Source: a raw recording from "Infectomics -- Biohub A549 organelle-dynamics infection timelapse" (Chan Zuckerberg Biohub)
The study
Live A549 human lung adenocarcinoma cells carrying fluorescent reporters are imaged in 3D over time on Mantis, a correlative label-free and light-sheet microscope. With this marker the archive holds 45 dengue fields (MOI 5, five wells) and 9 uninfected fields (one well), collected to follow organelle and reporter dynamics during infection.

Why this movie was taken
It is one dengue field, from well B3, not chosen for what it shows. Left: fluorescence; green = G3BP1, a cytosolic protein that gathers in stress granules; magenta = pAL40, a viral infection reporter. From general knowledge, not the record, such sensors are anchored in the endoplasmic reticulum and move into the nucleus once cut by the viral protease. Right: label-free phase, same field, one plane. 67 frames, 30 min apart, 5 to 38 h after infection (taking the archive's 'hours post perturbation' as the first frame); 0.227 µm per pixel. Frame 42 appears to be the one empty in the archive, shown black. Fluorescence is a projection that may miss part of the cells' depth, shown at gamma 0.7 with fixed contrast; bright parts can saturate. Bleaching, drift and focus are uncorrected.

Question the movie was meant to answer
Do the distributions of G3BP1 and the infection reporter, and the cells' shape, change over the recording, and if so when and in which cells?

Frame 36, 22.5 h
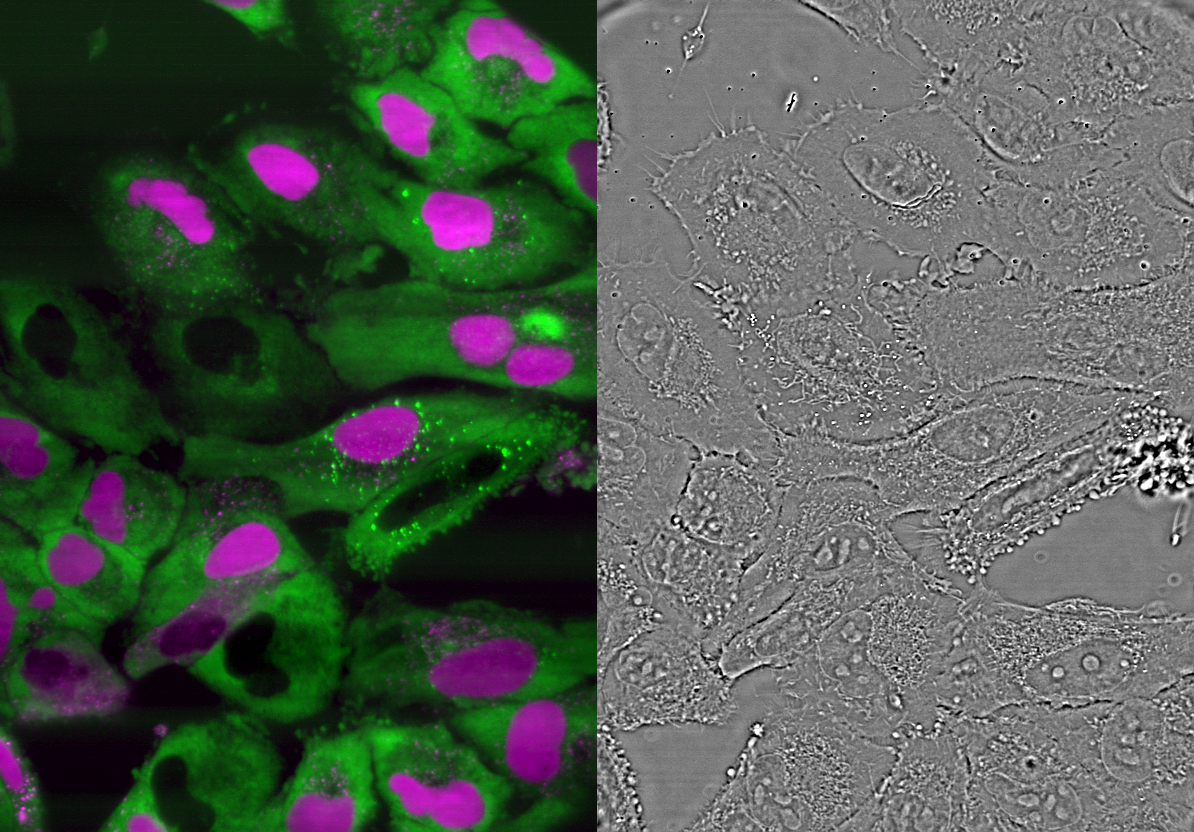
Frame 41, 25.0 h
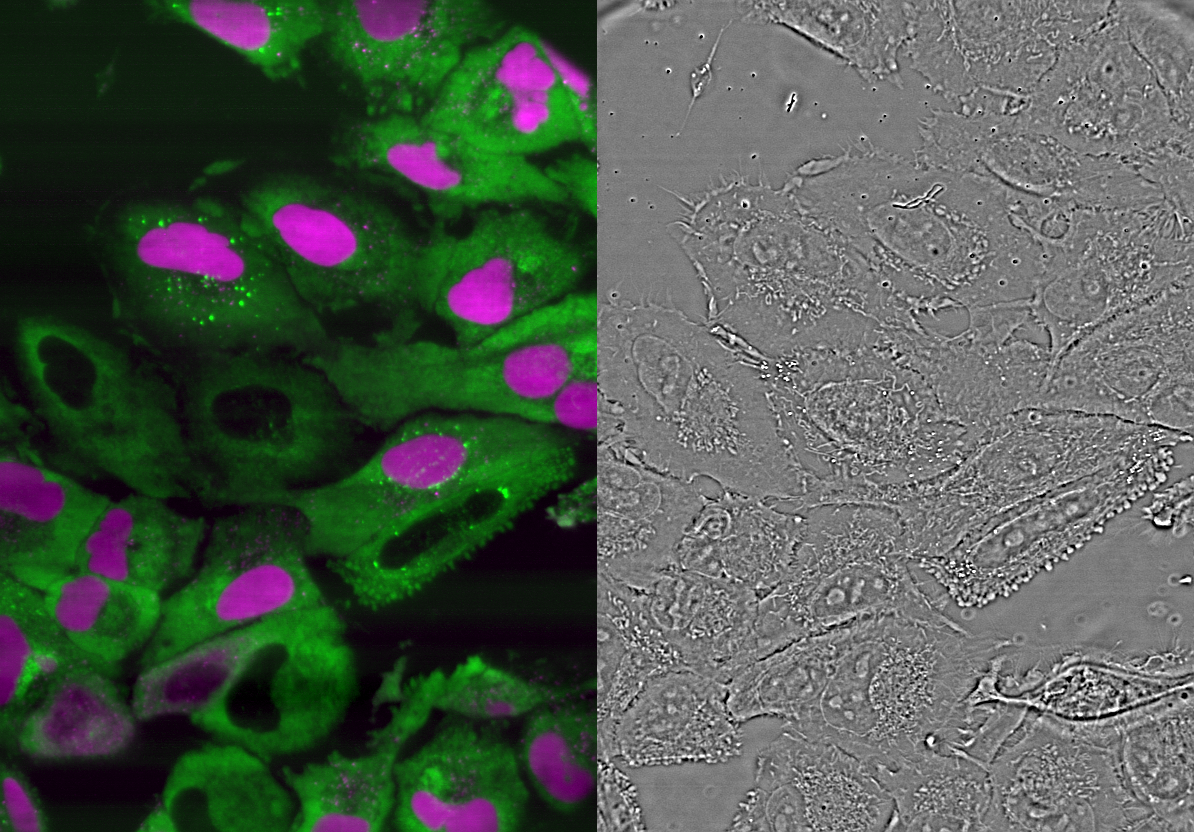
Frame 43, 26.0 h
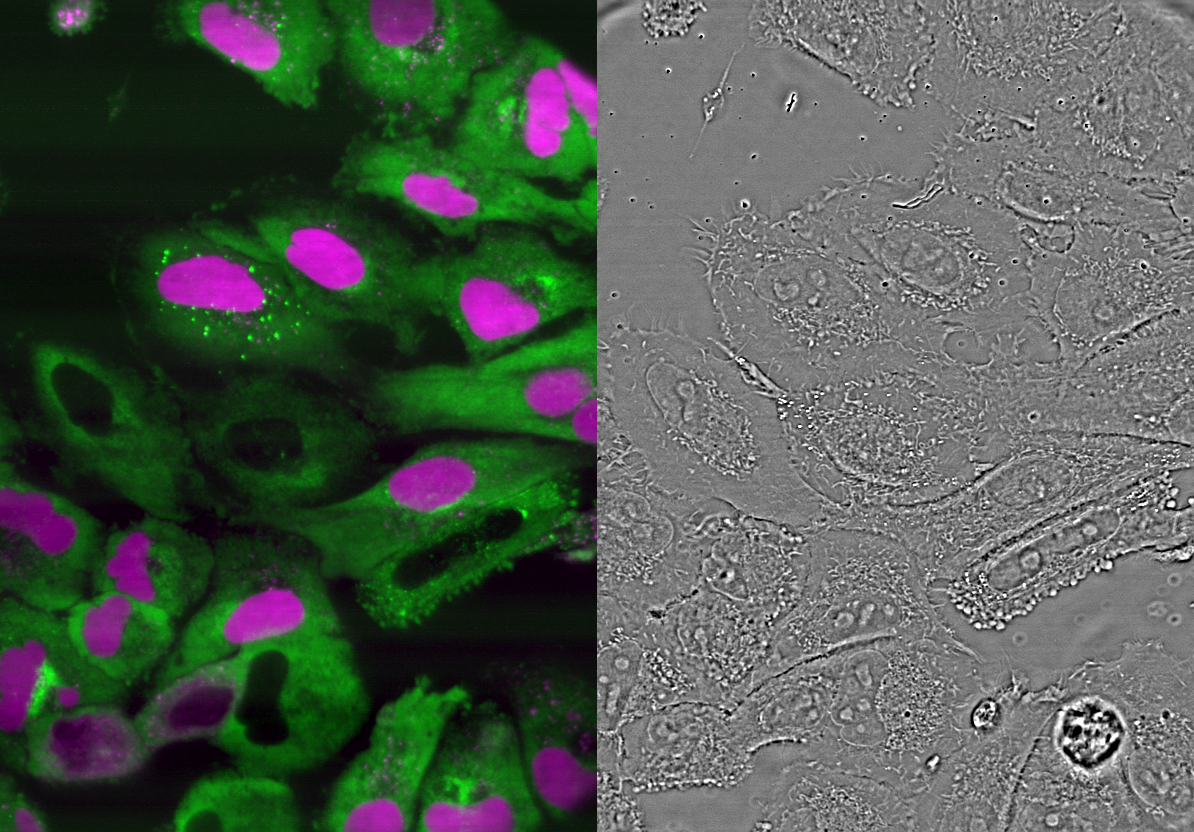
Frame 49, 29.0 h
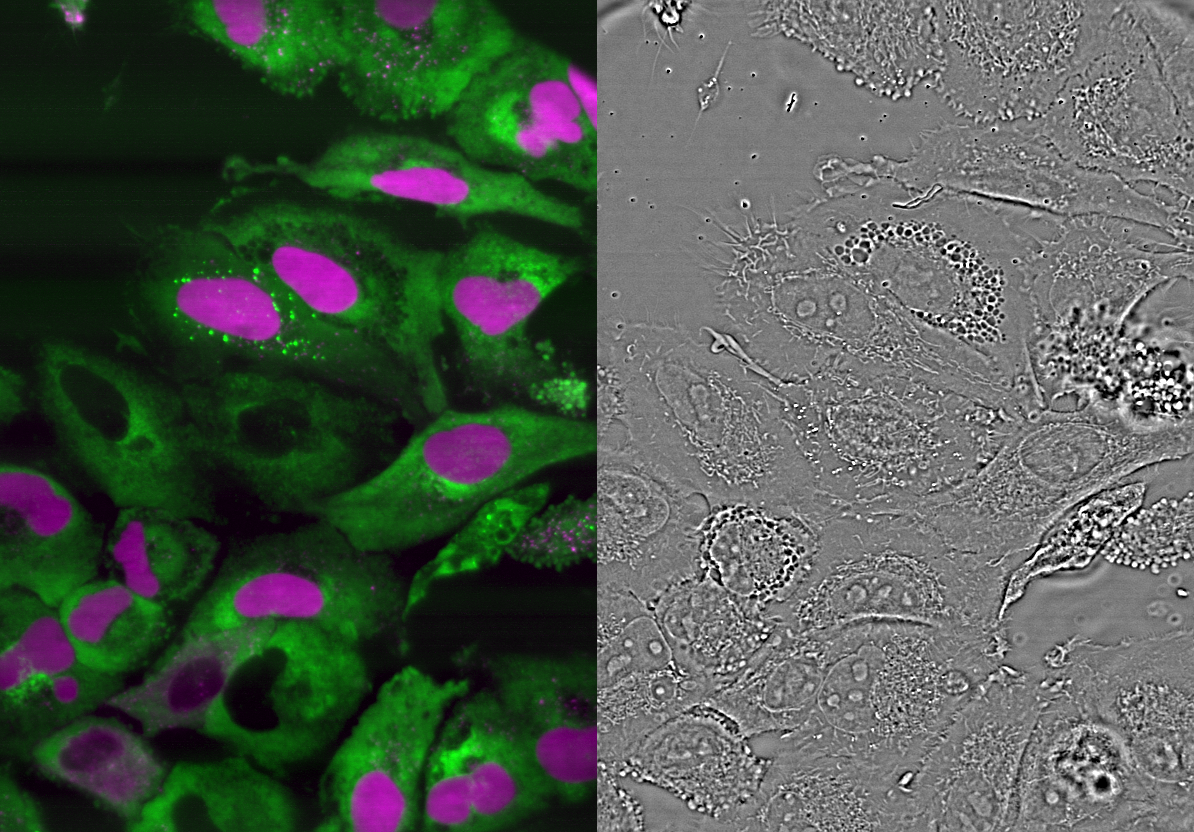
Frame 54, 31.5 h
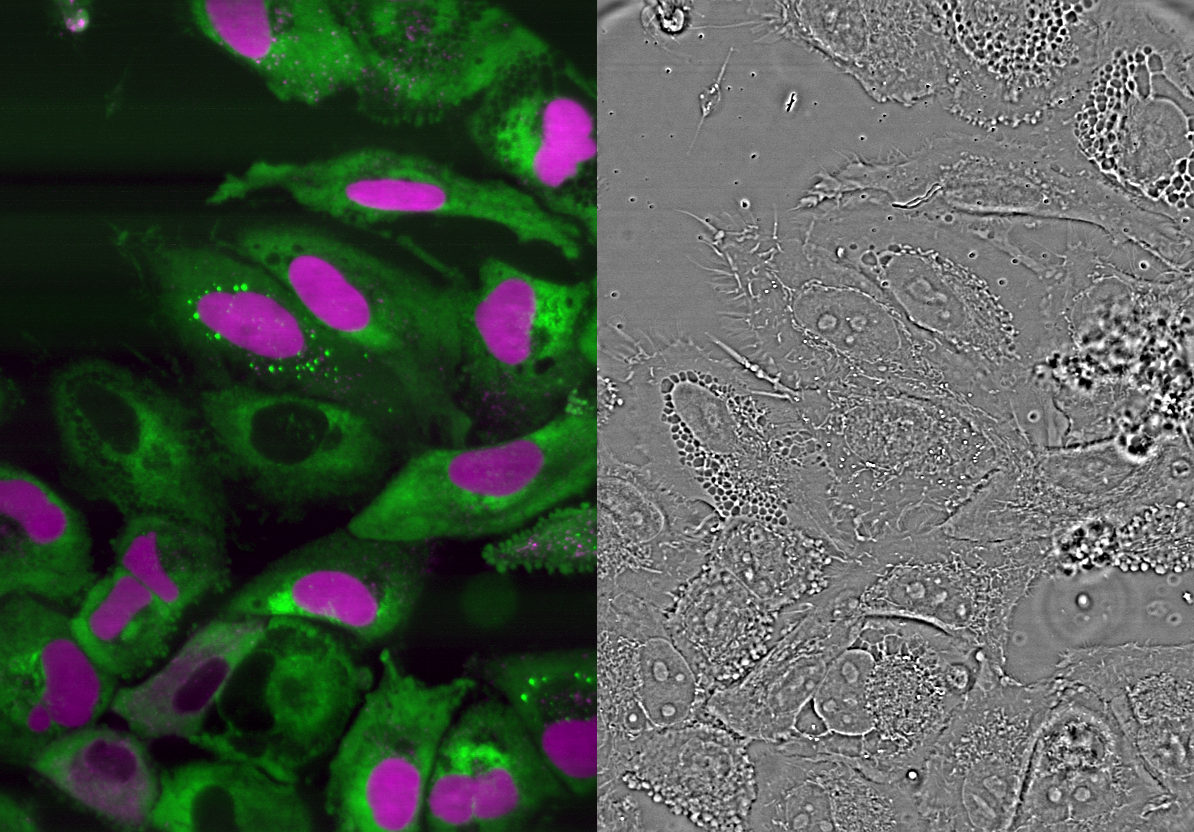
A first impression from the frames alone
G3BP1 forms an irregular juxtanuclear mass distinct from round stress granules. Seen: from about 21.5 h G3BP1 collects into single, grainy or compact masses against nuclei, sometimes brighter than anything else in the cell (upper-right cell, 33 to 38 h). In the lower central and left dark-nucleus cells no scattered granules were seen first. Known: stress granules are usually multiple, rounded and scattered. Inference: the mass could be G3BP1 at dengue-remodelled ER, an aggresome-like deposit, or a pericentrosomal pool; flavivirus RNA and proteins are reported to interact with G3BP1. No viral or ER marker is present, and local thickness contributes in a projection.

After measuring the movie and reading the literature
Stress-granule protein masses beside nuclei, two emptied suddenly
In three dengue-infected fields the stress-granule protein G3BP1 gathered in irregular masses beside the nucleus; of seven masses followed closely, two lost about half or more of their brightness within 30 minutes as small granules appeared, four persisted, and one left the field.

What cannot be tested comes first. These movies carry no marker for ER, viral RNA, viral protein or centrosome, so the nature and cause of the G3BP1 masses remain inference. Automatic detectors did not give an unbiased infected-versus-uninfected count.

The observation itself holds. G3BP1 gathers into an irregular mass against the nucleus in 5 of 5 named cells and in 3 of 3 dengue fields. I saw none in 2 of 2 uninfected fields, both from one well. Label-hidden scoring agreed in direction (strict 3/30 dengue-late crops from two cells, 0/27 uninfected, 0/15 early; lenient 9/30, 1/27, 0/15), but it was not fully blind.

Of seven masses followed closely, two emptied abruptly, four persisted and one left the field. In the left dark-nucleus cell the mass reached eight times the cytosol, unsaturated, then fell from 0.65 to 0.28 in one 30-min interval while small granules appeared. Field brightness was flat and a neighbour kept its mass. The phase-textured region beside the nucleus stayed in place. In B2 the mass fell from 0.705 to 0.372 in one interval, after an earlier slow decline, with granules appearing; it partly recovered and the cell later died. Phase was not examined there.

Several measurements limit this. Granules coexist with the mass in the upper-right and A3 cells, so the two states are not exclusive. The central cell seems by eye to lose granules as its mass forms, but its peak count barely falls. In the left cell summed signal drops and cytosol hardly rises, so transfer into granules or cytosol is unproven.

Could the projection have made it? Faint early patches may be thickness, and axial movement out of the projected depth could mimic a loss. For the left cell the unchanged phase plane, neighbour and field argue against this; for B2 it is less secure. Frames 30 min apart give only an upper bound on speed.

The likeliest reading is reversible G3BP1 enrichment at a juxtanuclear compartment, perhaps dengue-remodelled ER (about 45%). An aggresome is a poor fit for the two that emptied but could fit the four that persisted.

There is no source paper. The nearest paper opened shows G3BP1 with dsRNA in fixed Zika-infected cells (PMC6613768); HCV gives a two-structure precedent (PMC13387004). What is left as new is live build-up and sudden release in dengue, in two cells. Deciding test: fix around dispersal and stain dsRNA, NS3, calreticulin and pericentrin, with 3D volume normalisation.

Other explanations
1. Thickness or projection. The projection may omit depth, so a mass moving axially out of it could mimic loss. Against: phase region, nucleus and neighbour's mass unchanged across the left-cell event, field median flat, new granules; ratio 8 unsaturated. About 10% for compact masses and dispersals; higher for faint early patches. Not excluded for B2, whose cell changes shape.
2. Aggresome or pericentrosomal deposit. For: single, at nuclear notches, 4 of 7 persist. Against: loss in 2 of 7 and a reticulated form. About 20% overall, and it may hold for some cells only.
3. Cytosol squeezed beside the nucleus by vacuoles. For: masses often form as vacuoles expand. Against: upper-right and left masses stay or brighten after vacuoles go. About 10% as sole cause.
4. Golgi, centrosomal or autophagic compartment rather than viral ER: not separable without markers; about 20%.
5. Dying-cell change: the B2 cell dies about 2.5 h after dispersal; the left main cell stays spread to the end. About 5-10%.
6. Reporter overexpression: bright uninfected cells lack masses, but infection combined with overexpression is possible.

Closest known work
NEAREST OPENED: PMC6613768 (passages read): in fixed Zika-infected Huh7 cells G3BP1, diffuse in mock cells, strongly colocalises with dsRNA, partly with NS5, and sediments with replication complexes. Same: G3BP1 relocalised in flavivirus infection. Left as new: dengue, living cells, hours-long build-up, and sudden dispersal in 2 of 7 masses.
PMC4081823 (passages read): DENV-2 3'UTR RNA colocalises with G3BP1 in cytoplasmic puncta, fixed Huh-7, 24 h. No juxtanuclear mass or time course.
PMC13387004 (passages read): HCV; G3BP1 in stress granules and in rings on lipid droplets, which can coexist; droplet recruitment reversible with 1,6-hexanediol while Core and NS5A stay. Closest concept, and its coexistence matches 2 cells here; differs in virus, compartment, drug and fixation.
PMC10830107 (passages read): viral RNA co-condenses with G3BP1; in SARS-CoV-2 infection dsRNA moves from a perinuclear organelle to dispersed granules when translation initiation is inhibited, and G3BP1 is excluded from that organelle, which is unlike the present mass.
PMC11962251 (review, passages read): says flaviviruses recruit G3BP1 from disassembled granules to replication sites; cites Xia 2015 on G3BP1 granules in dengue-infected lung epithelial cells and HCV stress-granule oscillation (neither opened).
PMC12282152 (abstract only): an arterivirus recruits G3BP1 to replication sites.

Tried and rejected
Measurements that failed or went against the reading:
- Local-mean patch detector flagged brightness differences everywhere, 38 patches in frame 1.
- Nucleus-ring detector did not separate infected from uninfected at 1.8x. Late p90 was 4.48 (main) and 3.49 (A3), but 2.29 in B2 against 2.30 and 2.64 in controls. Contrast above 3 in frames 34-67: 7/109, 6/83, 11/89 dengue; 3/113, 5/136 uninfected. Above 3.5 the uninfected A1_002001 field still had 3/136, more than B2's 2/83 in count. Unbiased prevalence is therefore not established.
- The central cell's granule count barely falls, and granules coexist with masses in the upper-right and A3 cells.
- The B2 granule rise lasts one frame (14, 25, 10).
- The detector also fires on vacuole walls and filopodia (17-26 at left-cell frames 54-58), so granule timing rests mainly on images.
- Magenta at the mass: 1.0-1.2 in the left cell, so no large bleed-through; 1.2-2.1 in the central cell once the mass forms, confounded by nuclei.
- Central-cell phase shows no distinct change I could assign to the mass.
Checks returned nothing; a check failed to import. All tool calls are used.

